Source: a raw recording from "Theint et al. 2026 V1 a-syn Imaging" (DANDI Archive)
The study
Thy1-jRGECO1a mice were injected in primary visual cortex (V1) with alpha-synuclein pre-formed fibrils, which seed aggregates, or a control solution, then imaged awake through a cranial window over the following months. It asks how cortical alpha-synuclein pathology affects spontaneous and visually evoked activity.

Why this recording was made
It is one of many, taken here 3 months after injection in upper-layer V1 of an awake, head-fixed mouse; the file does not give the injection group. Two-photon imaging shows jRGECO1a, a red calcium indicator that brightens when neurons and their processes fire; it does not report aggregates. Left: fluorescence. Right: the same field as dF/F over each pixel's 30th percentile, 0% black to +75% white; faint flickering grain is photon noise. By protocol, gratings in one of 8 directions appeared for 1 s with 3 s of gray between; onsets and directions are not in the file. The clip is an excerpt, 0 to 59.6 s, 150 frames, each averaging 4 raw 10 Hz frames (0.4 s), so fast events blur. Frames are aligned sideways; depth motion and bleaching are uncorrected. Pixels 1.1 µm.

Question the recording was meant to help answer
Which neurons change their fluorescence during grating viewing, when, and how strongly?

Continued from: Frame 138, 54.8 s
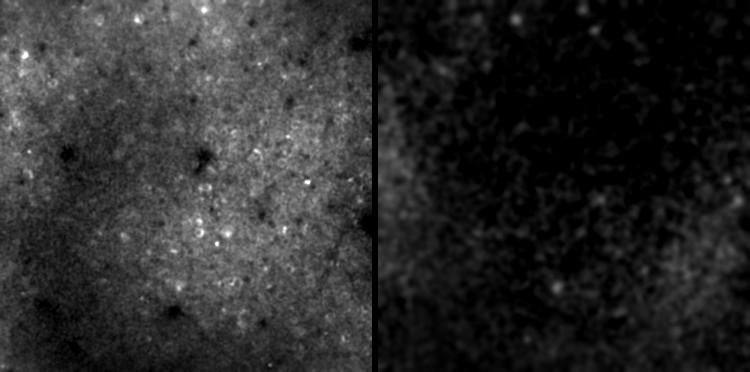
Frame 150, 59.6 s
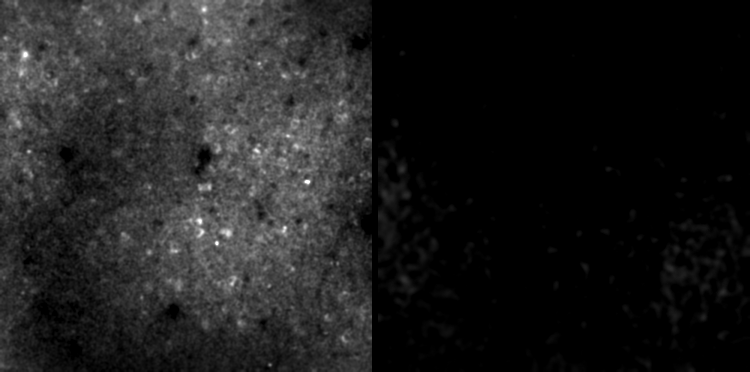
V1 stays active through a roughly 3 s surge in which different neurons peak at different times, then falls nearly silent. Neuropil dF/F rises widely by 55.6 s, with many weak somata above it, mostly on the right. At 56.0 s a soma below the central vessel flashes strongly for about one frame. The right-edge ring soma, the one that saturated at 52.0 s, brightens from 56.0 s, stays near the top of the scale to 57.6 s, weakens at 58.0 s and is gone by 58.8 s, which means sustained spiking. It starts 4 s after its last burst, at the same point of the cycle as at 16.4, 20.0 and 24.0 s.

Another soma just below the central vessel and one right of the lower vessel are bright at 58.0 s, and the upper-edge soma fires from 58.0 through 58.8 s, again close to 4 s after its 54.4 s response. These two cells occupy opposite parts of the grating cycle, so one may answer the grating and the other its offset or the gray period; without onset times I cannot say which. By 59.6 s dF/F is near zero almost everywhere except faintly at lower right and the left edge, where the raised baseline persists. Field brightness shows no steady decline over the clip, so bleaching does not explain the quiet.

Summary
In upper-layer V1 of this awake mouse, spikes admit calcium into mainly pyramidal neurons and brighten jRGECO1a. In Thy1-jRGECO1a mice the signal halves in about 0.11 to 0.18 s [PMC6181368], so one-frame flashes can be real and cells lit for several frames must keep spiking. Activity was sparse and intermingled, passing between changing sets of neurons. An opening patch toward the left edge was silent by 1.2 s and briefly returned at 4.4 to 4.8 s. Scattered bursts came near 11.2, 20.8, 28.4 and 37.6 s. Some cells kept spiking, notably the upper-left soma from 44.0 to 45.6 and 48.0 to 49.2 s and a right-edge soma from 56.4 to 57.6 s. Between bursts V1 fell nearly silent, as at 26.0, 36.4, 40.0 and 59.6 s.

Field-wide surges, including those at 8.8, 18.0, 25.2, 46.4, 50.4 and 52.0 to 52.8 s, raised mean fluorescence 13 to 24% above its median. Tissue texture and vessel profiles changed little in most of them, so depth jumps are not the main explanation; small movement is possible at 8.8 and 50.4 s. A slow focal drift from about 42 s does alter the lower right and left edge. Another recording of this mouse without gratings has swings as large, so arousal or shared brightness changes probably contribute.

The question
Largely yes for which and when, not for direction. Of 182 spots that brightened, 52 repeated with a 4.0 s period at p below 0.01, where about 2 are expected by chance; no other period tested gave more than 6. The same 4.0 s peak appears in another mouse viewing gratings and in neither recording of this mouse before a black screen, so many neurons here followed the stimulus cycle. They form two groups at roughly opposite phases. The upper-edge soma responded in 14 of 15 cycles (2.4, 6.8, 11.2, 14.4 s and onward). The right-edge ring favoured the other half (8.4, 12.4, 16.4, 20.0, 24.0, 52.0, 56.0 s). Which group answers the grating and which its offset or the gray is unknown without onset times. The field as a whole also lifts at one point of the cycle; that rise is nearly uniform, so stray monitor light could add to neuropil input. The right-edge ring reached roughly +150%; most others rose less, and 0.4 s averaging blunts peaks. Other strong firing, such as the lower-edge soma (11.2, 46.4 to 47.2 s) and a separate soma beside it (52.4 to 52.8 s), followed no clear cycle by eye. Directions are not in the file, and one mouse of unknown group says nothing about alpha-synuclein.

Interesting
1. The upper-left soma flares repeatedly, staying bright for a second or more while surrounding neuropil falls. It could be unusually excitable, or driven by something its neighbours ignore. Fairly sure it fires; unsure why. Test: targeted recording, and direction tuning over many trials with running and pupil tracking.

2. Two groups of neurons lock to the cycle at opposite phases, and the right-edge ring is quiet when the upper-edge soma fires. One group could be suppressed by gratings, or respond to their offset. Sure of the locking, unsure of its meaning. Test: align to recorded onsets and vary the gray interval; offset responses should follow the end of the grating, and suppressed cells should fill the whole gray period.

3. Several compact spots stay bright with little dF/F. jRGECO1a is known to accumulate in lysosomes and respond less there [PMC4846379], which is the likeliest explanation; autofluorescent lipofuscin is another, and this recording cannot identify them as aggregates. Fairly sure they are mostly inactive. Test: spectral imaging, then matched histology for LAMP-1, phosphorylated alpha-synuclein and indicator, compared with control mice.

